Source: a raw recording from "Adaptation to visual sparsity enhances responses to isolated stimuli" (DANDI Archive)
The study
The authors use two-photon calcium imaging of genetically targeted neurons in the motion-vision pathways of living, head-fixed Drosophila viewing light and dark patterns. They ask whether and how these neurons adapt to stimulus sparsity, that is, whether contrast changes are rare and isolated or dense.

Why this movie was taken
It is one of many recordings covering several ON- and OFF-pathway cell types, and was not chosen for what it shows. Tm1 neurons (OFF-pathway medulla cells) express GCaMP6f (brighter = more calcium) in a female 2-7 days old (w+; R41G07-AD/UAS-GCaMP6f; R74G01-DBD/+). One optic-lobe plane. Top: background-subtracted fluorescence. Bottom: difference from each pixel's median in this clip (grey none, white brighter, black dimmer). The clip is one minute, starting 12.8 min into a 15 min recording; clip time runs 0 to 59.69 s in 195 frames, each averaging 4 raw frames (about 0.31 s, from the stated 13 frames/s; the file also carries a conflicting rate of 3). Stimulus identity and times, and the spatial scale, are not recorded. Averaging and smoothing hide fast or fine changes. Speckle is photon noise; paired black and white edges may be tissue motion, faint stripes stray stimulus light. The picture may be rotated or mirrored.

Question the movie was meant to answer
How does calcium in Tm1 neurons change over time and across the field during visual stimulation, if at all?

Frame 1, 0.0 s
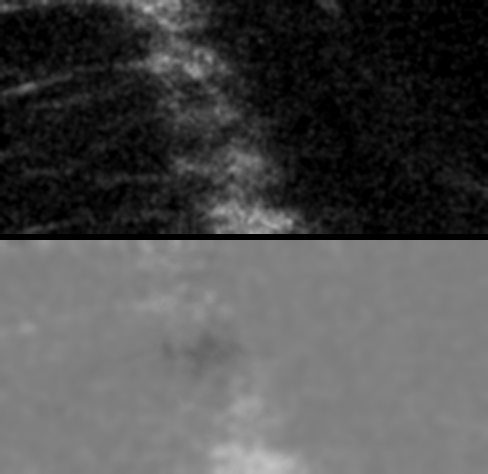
Tm1 neurons carry the OFF signal of fly motion vision. From other work, photoreceptors drive lamina cells such as L2, which excite Tm1 in the medulla when light dims. Each Tm1 serves one retinotopic column and sends an axon to the first lobula layer, where its cholinergic terminal feeds T5, the first direction-selective OFF cells. Dimming at one point in visual space should therefore raise calcium in one small part of the Tm1 array. GCaMP6f reports that rise, and the experiment asks whether it scales with how rare or dense contrast changes are.

Here, the GCaMP-filled processes form a patchy band crossed into by thin, roughly parallel fibres from one side. The band is probably the row of lobula terminals and the fibres their incoming axons, though a medulla layer is not excluded.

Calcium is already uneven along the band. The cluster at one end is well above its own median, a neighbouring stretch and part of one fibre are mildly raised, and a patch between the active groups is below its median. Because the difference is taken pixel by pixel, this is not just uneven expression. Different columns are probably at different phases of stimulus-driven activity, but with no stimulus record, one frame cannot show the cause.

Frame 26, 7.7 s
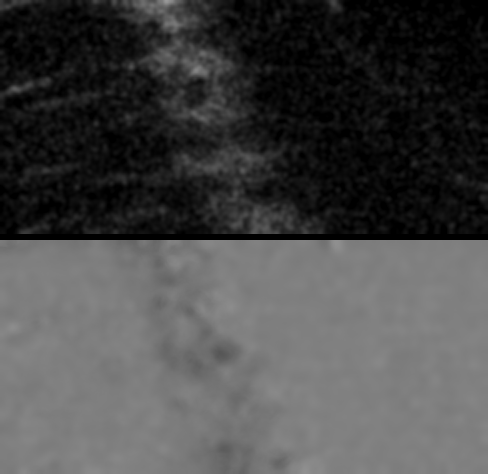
Tm1 neurons load and clear calcium repeatedly, and columns at the initially active far end lead those at the opposite, brightest-terminal end (the first end) by about 0.3 s. At 1.2 s the far end is full while the outermost first end is near its median; by 1.5 s the first end is full and the far end has mostly cleared. The first end also fills just after the far end at 2.5-2.8, 4.3-4.9 and 6.8-7.1 s, with the middle in between. All columns drop at 4.0 s and again by 7.7 s, when they lie somewhat below their medians.

Opposite changes in neighbouring columns argue against bleaching or a focus shift and fit retinotopic OFF input, probably dark features crossing neighbouring receptive fields in one direction. Simultaneous dimming with slower responses at the first end could also give a fixed lag, and the frames so far cannot exclude it.

Fibres brighten roughly with the clusters they enter, supporting the axon-and-terminal reading. Falls within 0.3-0.6 s suggest brief drive followed by calcium extrusion. Peak heights vary from wave to wave, but without stimulus times that is not evidence of adaptation.

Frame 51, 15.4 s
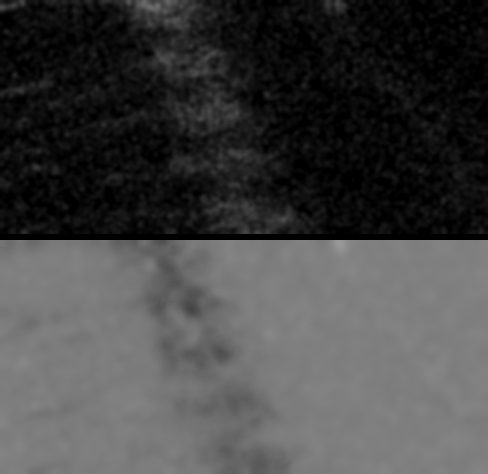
Tm1 terminals pass more waves of calcium from the far end to the first end, then the whole array falls. At 8.0 s the far end is high with the first end low; by 8.9 s the first end is full and the far end is back near its median. After a drop through 9.2-9.5 s, the far end peaks at 9.8 s, the middle at 10.2 s and the first end by 10.5 s. Another begins at the far end at 11.4 s, and nearly all columns stay raised from 11.7 to 12.6 s before the far end clears first. A last one passes from the far end and its neighbour at 13.5 s to the first end by 14.2-14.8 s.

The lag stays near 0.3 s although the waves come at irregular intervals, fitting successive dark features crossing these receptive fields in the same direction. The longer response at 11.7-12.6 s suggests overlapping input. Between waves the middle columns clear too, so OFF drive is broken rather than sustained.

By 15.1 s calcium survives only at the outermost first end, along with a thin process beyond the band beside it, which brightens as the first end clears and may serve columns reached still later. By 15.4 s every cluster is below its median.

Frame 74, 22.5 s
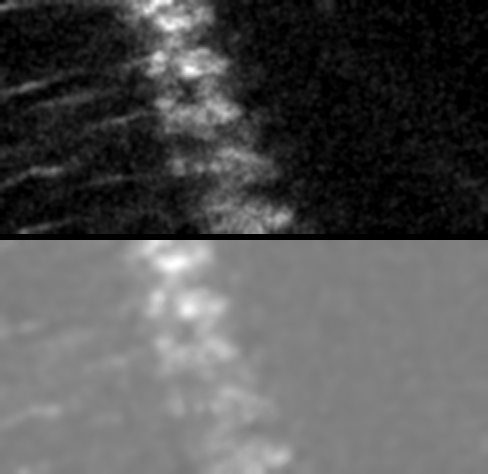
Tm1 terminals give one last partial response, fall quiet, then resume with the order of columns reversed. At 16.0 s the far half loads and fades by 16.6 s without the first end responding. All columns then sit at a floor until 18.5 s, with clusters and most fibres barely visible, probably because no strong dimming reaches them. Suppression by brightening is less likely, as Tm1 terminals gave no calcium response to bright bars in another study [PMC8371135].

At 18.8 s the outermost first end rises alone and the middle and far end follow at 19.1 s. The first end leads again at 19.7, 21.2 and 22.2 s, and the far end rises about 0.3 s later each time. At 22.5 s all columns are high, most strongly at the first end.

Until 15 s the far end led by a similar time. The same cells changing order argues against fixed differences in response speed, and fits dark features now crossing the receptive fields in the opposite direction. The process beside the first end switches too, lighting just before that end at 18.5 and 19.4 s instead of after it.

The rise at 19.1 s is smaller than that at 22.5 s, so the pause did not simply leave the first response largest.

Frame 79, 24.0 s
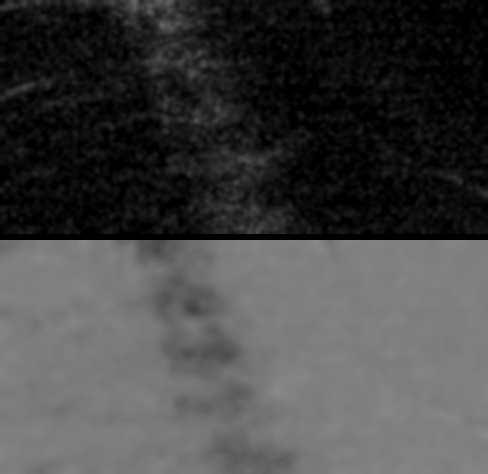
Tm1 terminals complete two quick sweeps from the first end to the far end, then the whole array clears. The wave that filled the first end at 22.2-22.5 s peaks at the far end at 22.8 s, as the first end drops. At 23.1 s the first end and middle have reloaded while the far end has eased, and by 23.4 s the outermost first end is back near its median and the far end is raised again. Both ends fall by 23.7 s, and by 24.0 s nearly all clusters lie below their medians, with one axon still faintly visible.

What looks like the ends trading calcium is therefore probably two dark features crossing neighbouring receptive fields about 0.6-0.9 s apart, each reaching the first end about one frame before the far end. GCaMP6f clears fast enough between them for the two responses to remain distinct.

A small focus shift would not make the ends alternate in this order. This second array-wide drop resembles that at 15.4 s, but it comes after completed sweeps, so it may be no more than a gap between dark features.

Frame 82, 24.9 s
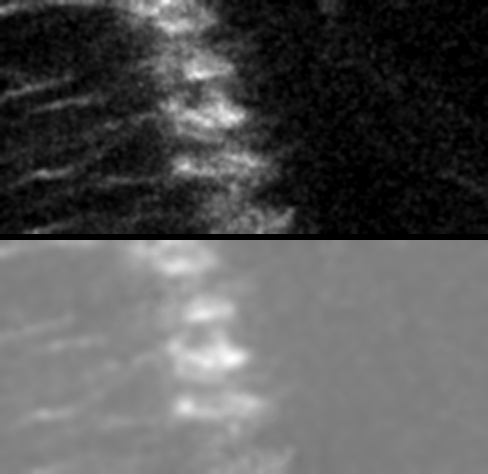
Tm1 neurons end their quiet spell and load calcium in sequence along the array. Clusters and most fibres stay low through 24.3 s. At 24.6 s the outermost first end and nearby axons rise while the middle and far end remain below their medians. By 24.9 s the middle columns have loaded strongly and more axons are lit, while the far end is only mildly raised.

The order repeats that of the waves since 18.8 s, and suggests a dark edge or feature crossing neighbouring receptive fields and reaching T5's inputs in turn. Simultaneous dimming with different column sensitivities is less likely, because the same columns responded in the opposite order before the pause at 17 s.

The thin process beside the first end is bright at 24.3 s, one frame before that end loads, as it was at 18.5 s. It therefore probably carries signals from a place in visual space that the feature reaches earlier.

The columns stay low only from 23.7 to 24.3 s, well under the roughly 2 s spent at the floor earlier, so this may be just a brief gap between dark events.

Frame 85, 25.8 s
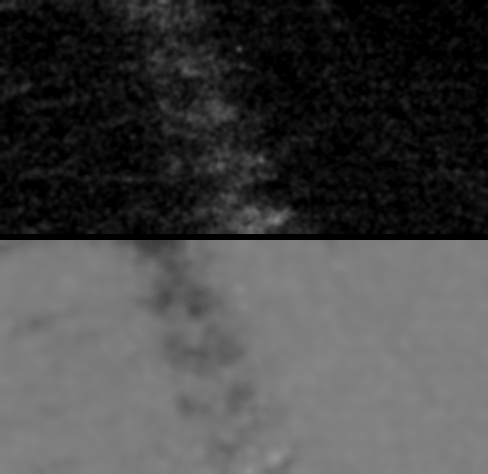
Tm1 neurons finish the response that began at 24.6 s, and they clear calcium in the same order they loaded it. At 25.2 s the far-end columns have filled while the middle is still high and the brightest-terminal end is easing. By 25.5 s that first end is below its median, the middle is mostly back near its own, and the far end stays strongly raised. At 25.8 s only a small part of the far end remains slightly raised, and most axons have faded.

The matching order of rise and fall strengthens the idea of a dark feature crossing neighbouring receptive fields, and makes simultaneous dimming with unequal sensitivity less likely. The steep drop, mostly within 0.3-0.6 s, probably reflects calcium extrusion as drive ends.

A second thin process beyond the band, this one beside the far end, is visible at 25.2-25.5 s together with the active far end. It is separate from the process beside the first end, which is dim now, and probably carries calcium signals from a part of visual space near that of the far columns.

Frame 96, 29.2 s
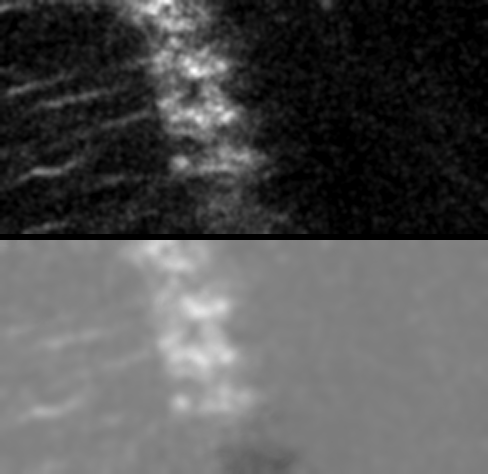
Tm1 terminals run through another wave of OFF drive, then begin a third. At 26.5 s calcium rises slightly at the first end while the middle and far end stay low. By 26.8 s the first end and middle are full, and by 27.1 s all columns are raised, the far end most strongly. By 27.7 s the first end has fallen below its median and the far end stays mildly raised, and at 28.0-28.6 s all columns are low. At 29.2 s the first end and middle have reloaded strongly with their axons, while the far end remains below its median.

The order from 24.6 s thus recurs, strengthening the idea that dark features cross these receptive fields repeatedly the same way. The middle is somewhat brighter at 29.2 s than at its peak near 26.8 s, so this repeat shows no decline, although stimulus strength is unknown.

At 26.5 s a few axons nearest the first end outshine most terminals. Conduction is too fast to explain this, so these axons probably serve columns beyond the visible first end, which the feature reaches sooner. The process beside the first end is bright at 26.2-26.5 s and again at 28.9 s, each time just ahead of the first end.

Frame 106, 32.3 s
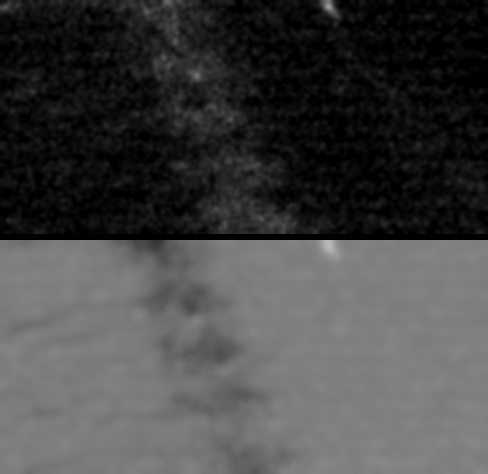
Tm1 terminals respond to three closely spaced bouts of OFF drive, then the whole array clears. The first end and middle, full at 29.2 s, hand over to the far end at 29.5 s, lie below their medians by 29.8 s and reload strongly by 30.2 s. The far end follows at 30.5 s, and by 30.8 s only its tip is raised. The first end loads again at 31.1 s and nearly all columns are raised at 31.4 s; by 31.7 s the outermost first end has dropped to about its median while the middle and far end stay high, and by 32.3 s all lie below their medians and the axons have faded.

The far end lags again by about 0.3 s, supporting dark features that repeatedly cross these receptive fields in the same direction, now roughly a second apart. The first two peaks look similar, so no obvious decline accompanies repetition, although stimulus strength is unknown.

The process beside the first end brightens at 29.8, 30.8 and 32.3 s and is dark at 31.7 s. The first two times come one frame before the first end loads, so it probably responds to the same features slightly earlier; the third comes while the whole array is low.

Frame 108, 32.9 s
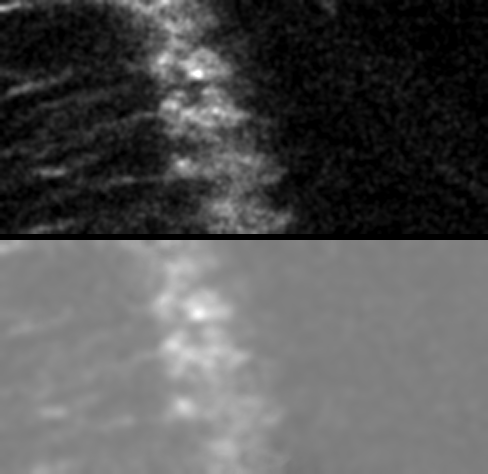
Tm1 terminals start another wave of OFF drive, and calcium again spreads along the array from the brightest-terminal end. By 32.6 s the outermost clusters at that end are above their medians and the brightest cluster is near its own. The middle and far end are still below theirs, and the far end has dimmed slightly further. By 32.9 s the brightest cluster and middle are strongly loaded and the far end is mildly raised.

One part of the array clearing while another loads is hard to explain by a focus shift. The axons follow the same order: those nearest the first end light up by 32.6 s, and those running toward the far half brighten clearly by 32.9 s. This strengthens the reading that they supply these terminals in retinotopic order. The wave probably reflects another dark feature crossing neighbouring receptive fields, about 1.5 s after the last.

The process beside the first end was already bright at 32.3 s, persists at 32.6 s and nearly vanishes at 32.9 s, so it runs ahead of the array in this wave too.

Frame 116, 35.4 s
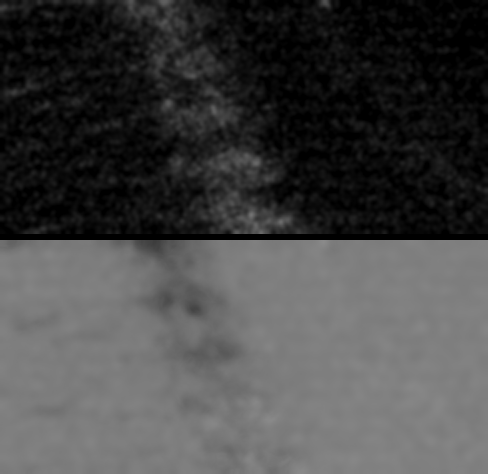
Tm1 terminals carry two more waves of OFF drive along the array, then mostly clear. In the wave begun by 32.6 s, the first end and middle stay full through 33.5 s, when the far end is also high. By 33.8 s calcium has drained from the outermost first-end clusters while the far end is still near its peak, and by 34.2 s only the far tip remains slightly raised. The outermost first-end clusters and their axons reload very strongly by 34.5 s, as the far end falls below its median. By 35.1 s they have cleared and the far end is raised; by 35.4 s the far end is near its median and the rest below.

Same-direction repeats further support successive dark features crossing these receptive fields. Far-end levels at 33.8 and 35.1 s are roughly similar, so adaptation is not evident.

The process beside the first end is bright at 34.2-34.5 s, just before and as that end loads, and dim at 33.8, 35.1 and 35.4 s. This repeats its lead in the preceding waves, so it probably responds to the same features slightly earlier.

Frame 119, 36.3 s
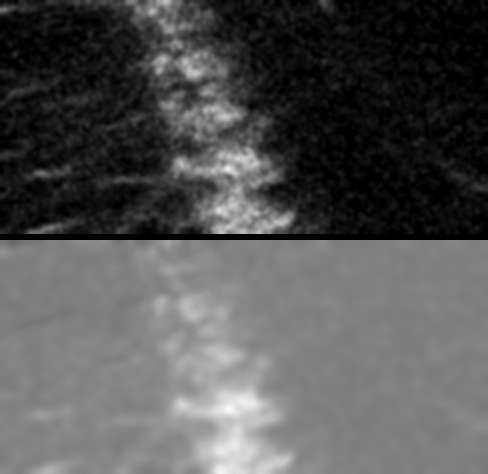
Tm1 terminals finish clearing calcium, then carry another wave of OFF drive from the first end to the far end in about 0.3 s. By 35.7 s every cluster is below its median. By 36.0 s the first-end clusters and nearby axons have loaded strongly while the far end stays low. By 36.3 s the outermost first-end clusters have mostly cleared, the middle is raised and the far end is fullest.

First-end loadings at 34.5 and 36.0 s are about 1.5 s apart, so repetition continues but not at a fixed one-second beat. This fits dark features crossing neighbouring receptive fields in the same direction.

At 36.0 s a small spot on the axon-facing side of one far-half cluster, and the axon meeting it, lead the rest of that cluster. Conduction is too fast to explain this, so that spot probably belongs to a column nearer the first end in visual space, which the feature reaches earlier.

The process beside the first end is bright at 35.7 s, one frame before the first end loads, and dark by 36.3 s; the faint process visible then is the one beside the far end, alongside the active far columns.

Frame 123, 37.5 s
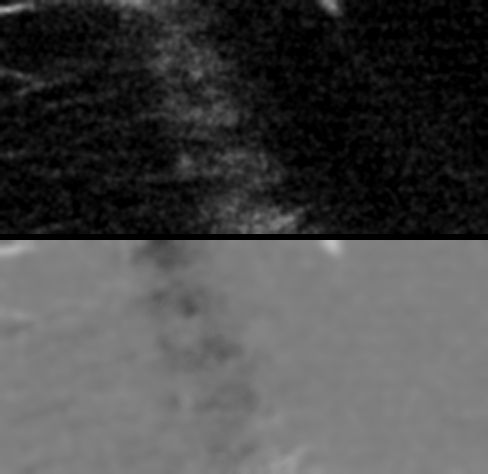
Tm1 terminals finish one wave of OFF drive, carry a complete second one, and clear again. The far end eases by 36.6 s while the first end falls below its median. By 36.9 s the first end and middle have loaded strongly with several axons, and the far end is only mildly raised. By 37.2 s the outermost first-end clusters have cleared and the far tip peaks; by 37.5 s only that tip stays slightly raised. First-end loading now repeats after about 0.9 s without obvious weakening, so the spacing is irregular, probably set by when dark features arrive.

At 36.6 and 37.5 s, with the first end low, an axon and a small patch of terminals at its very edge light up together with the process beside the first end. These probably serve columns that each feature reaches before the first end. A brief tissue shift is a weaker explanation, because the process keeps the same one-frame lead in wave after wave and the clusters stay roughly in place.

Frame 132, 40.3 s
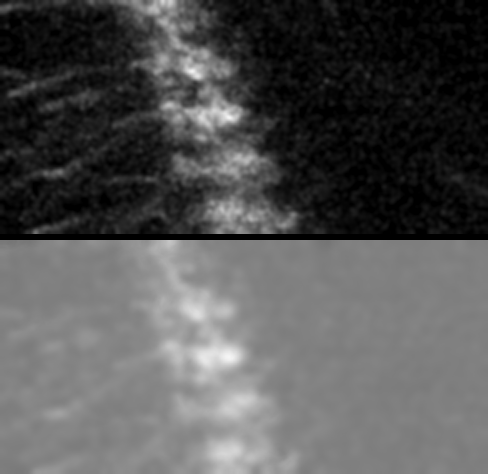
Tm1 terminals finish another wave of OFF drive, rest for about a second, then respond strongly again from the first end. The first end and inner columns fill at 37.8 s with the far end low, and by 38.2 s the middle and far end have loaded while the outermost first end is back near its median. Most of the calcium signal drops by 38.5 s, then sinks more slowly to a low at 39.1 s, probably as residual calcium clears and GCaMP6f unbinds it.

By 40.0 s the first end, middle and their axons are very bright while the far end is still low; by 40.3 s the first end has eased and the far end has filled, keeping the usual order.

The strong first-end response after a pause could reflect recovery from adaptation, but the far end is no brighter than at 38.2 s, and a stronger or larger dark feature would explain it too.

The process beside the first end, bright at 37.5 s before the first wave, stays dark through the rest and lights again at 39.7 s while every cluster is still low, one frame before the new wave. This supports visually driven activity that runs ahead of the first end.

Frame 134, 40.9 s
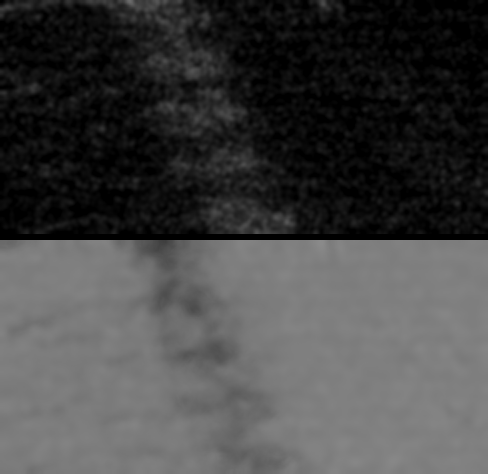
Tm1 terminals finish the strong wave that began by 40.0 s and clear their calcium from the first end to the far end. By 40.6 s the first end has already dropped slightly below its median and the middle is near its own, while the far end stays mildly raised. By 40.9 s every cluster lies below its median, most deeply in the first end and middle, and nearly all axons have faded.

The staggered fall again fits a dark feature leaving neighbouring receptive fields in turn. Even this strong response mostly clears within about 0.6 s, so OFF drive probably ended promptly and extrusion removed the calcium. Active suppression cannot be separated from simple loss of drive in these frames.

The process beside the first end is only near its own median by 40.9 s, without the clear brightening that came before earlier waves. If it responds ahead of the array, no new feature is yet approaching the first end.

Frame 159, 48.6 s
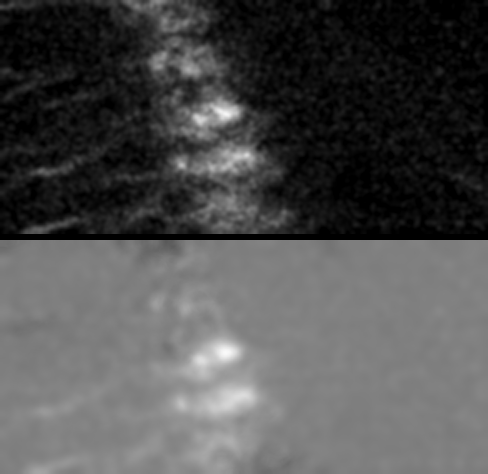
Tm1 terminals stay quiet for about two seconds, give a few weak and patchy responses, then recover more strongly. Calcium sits at its floor from 41.5 to 42.5 s, probably because no strong dimming reaches these columns. The inner first end and middle rise mildly at 43.4 s, with the outermost first end and far tip below their medians. The first end's outer edge loads alone at 44.3 s, and by 44.9 s the far end is only near its median with the middle low. These small dark events seem to reach only some columns.

All columns are low again at 46.2-47.1 s. The first end's outer edge rises at 47.4 s, followed at 47.7 s by the middle, including one very bright cluster, and more weakly by the far half. At 48.3 s the first end and middle are strongly raised; by 48.6 s two middle clusters are very bright while the outer edge has cleared. Both rounds run the usual way, though the far tip hardly joins.

The strong middle response follows low calcium, but a stronger or better-aligned feature explains it as well as recovery from adaptation. The process beside the first end stays near or below its median, so it does not accompany every response.

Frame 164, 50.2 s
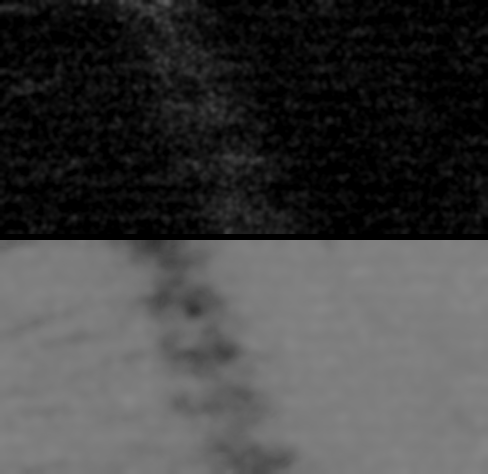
Tm1 terminals lose their OFF drive and clear calcium across the whole array, then stay quiet for at least half a second. The largest fall comes by 48.9 s, when the two brilliant middle clusters drop to about or below their medians while both ends are already below theirs. By 49.2 s every cluster is low. The decline then slows, reaching a floor by about 49.5 s that holds through 50.2 s, with only faint terminals and almost no axons. A steep fall with a short tail fits drive stopping promptly, followed by extrusion of residual calcium and its release from GCaMP6f.

The far tip never loads as the middle empties, so the wave that had passed from the first end to the middle by 48.6 s died out before reaching the last columns. The dark feature probably vanished, weakened or left the line of these receptive fields. A focus shift could contribute little, because the residual clusters keep their places.

The process beside the first end stays dim, with no brightening that would announce a new wave.

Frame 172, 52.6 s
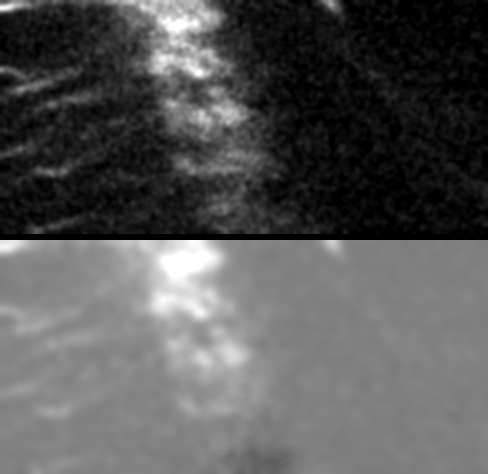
Tm1 neurons leave their quiet spell with a weak response in the middle and far half of the array, then build a strong one from the first end. Calcium stays low through 50.5 s. At 50.8 s the middle rises to about its median while the first end stays at its floor; by 51.1 s the middle is fading and part of the far half is slightly above its median, and by 51.4 s both have fallen back. The outer first end is above its median by 51.7 s and climbs further by 52.3 s. By 52.6 s the first end, middle and many axons are very bright, while the far tip is still low.

The opening response still moves toward the far end but starts midway, probably because a weak dark feature reached only those columns, before another entered at the first end. The weak response came first after the rest and the strong one about 1.5 s later, so differing or overlapping dark input explains the sizes better than recovery from adaptation alone.

The process beside the first end brightens strongly only at 52.6 s, together with the first end rather than ahead of it, so its lead does not hold for this slower build-up.

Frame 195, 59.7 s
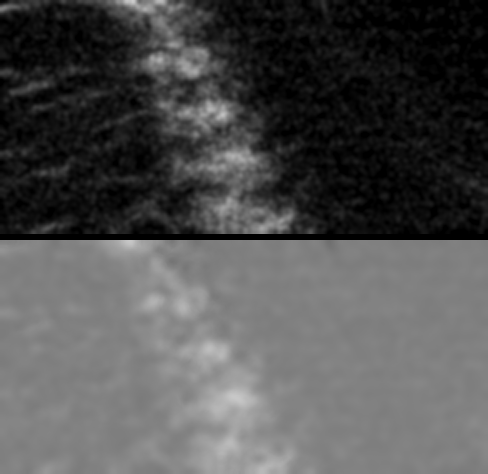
Tm1 terminals keep receiving OFF drive to the end of the clip, in repeated waves from the first end to the far end. After the strong first-end response at 52.6 s, all columns are raised at 53.2 s, and by 53.8 s the first end is near its median while the far end is still raised. The first end reaches its highest level of the clip at 54.5 s and the far end fills at 54.8 s. Only the far tip is strongly raised at 56.0 s. The first end then peaks at 56.6, 57.8 and 58.8 s, each time with the far end highest about 0.3-0.4 s later, and by 59.7 s the middle and far half outlast it.

This fits dark features crossing the mapped columns one after another, often entering as the previous one leaves. Successive peaks at the first end vary without steady decline, and its inner cluster is fullest at 58.8 s, so repetition brings no consistent weakening. First-end peaks exceed those before 41 s, more so than at the far end, probably from stronger local input, though a slight focus change could add.

The process beside the first end is bright at 54.2, 56.0, 57.5 and 58.5 s, one or two frames before first-end peaks, and dark at 59.7 s, when no new wave is building.

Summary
Tm1 neurons carry column-by-column OFF signals toward T5. Known circuitry has lamina cells such as L2 excite Tm1 when light dims [PMC6338461]. Here, GCaMP6f shows calcium rising and falling repeatedly in what are probably lobula terminals and their incoming axons.

Calcium travels along the array in waves, and their direction reverses. From 0 to about 15 s the far end leads and the brightest-terminal first end follows about 0.35 s later, for example at 6.8-7.1 and 9.8-10.5 s. After a partial far-half response at 16.0 s, the array stays at its floor from about 16.6 to 18.5 s. From 18.8 s the first end leads and the far end follows about 0.3 s later, clearly at 24.6-25.8, 30.2-30.5, 36.0-36.3 and 40.0-40.3 s. Each wave fits a dark feature crossing neighbouring receptive fields, with extrusion clearing calcium as drive ends.

Another low period at 41.5-42.5 s is followed by weak, patchy responses, then a stronger pair at 47.4-48.6 s and a floor at 49.5-50.5 s. The first end is strong again at 52.6 s, and waves in the same direction continue to 59.7 s.

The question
This movie answers the question partly. Tm1 calcium clearly changes over time, with strong rises, falls mostly within 0.3-0.6 s, irregular intervals of roughly 1-2.5 s between major waves, and low spells of about 1-2 s. It also differs across the array: at 6.8 s the far end is full and the first end low, while at 40.0 s the opposite holds. The low-calcium floor does not fall steadily, so bleaching is not an important cause.

Opposite changes in neighbouring clusters, in an order that reverses, are hard to explain by movement, bleaching or fixed differences between columns. Stimulus times are missing, so dark input is an inference. Adaptation to sparsity is not answered: from 18.5 to 41 s peaks did not shrink with repetition or grow after longer gaps, but stimulus strength is unknown.

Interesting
1. The sweep reverses. The same columns respond in far-to-first order before the pause at 17 s and first-to-far order after it. This makes one-way signalling along the array or fixed column delays unlikely, and probably means that the stimulus changed its direction of motion; confidence is high for the reversal and moderate for its cause. Recording with stimulus times and mapped receptive fields would test this, and full-field dimming should abolish the lag.

2. A spot on the axon-facing side of one far-half cluster behaves separately. It rises with the axon that meets it, slightly leads its cluster in first-to-far waves and slightly lags it in far-to-first waves. It is probably a single column's terminal with a receptive field nearer the middle columns; confidence is moderate. Single-cell labelling would test this.

3. Two thin processes run beyond the band. The one beside the first end follows that end by about 0.3 s before 15 s and usually leads it by the same time from 18.5 to 41 s; the one beside the far end rises and falls with the far columns. They are probably axons of Tm1 cells, or of other labelled cells, looking at different places. The reversing lag makes focus shifts a poor explanation, but their identity is uncertain. The lead is less regular after 41 s. Volumetric imaging with a calcium-insensitive marker could decide.

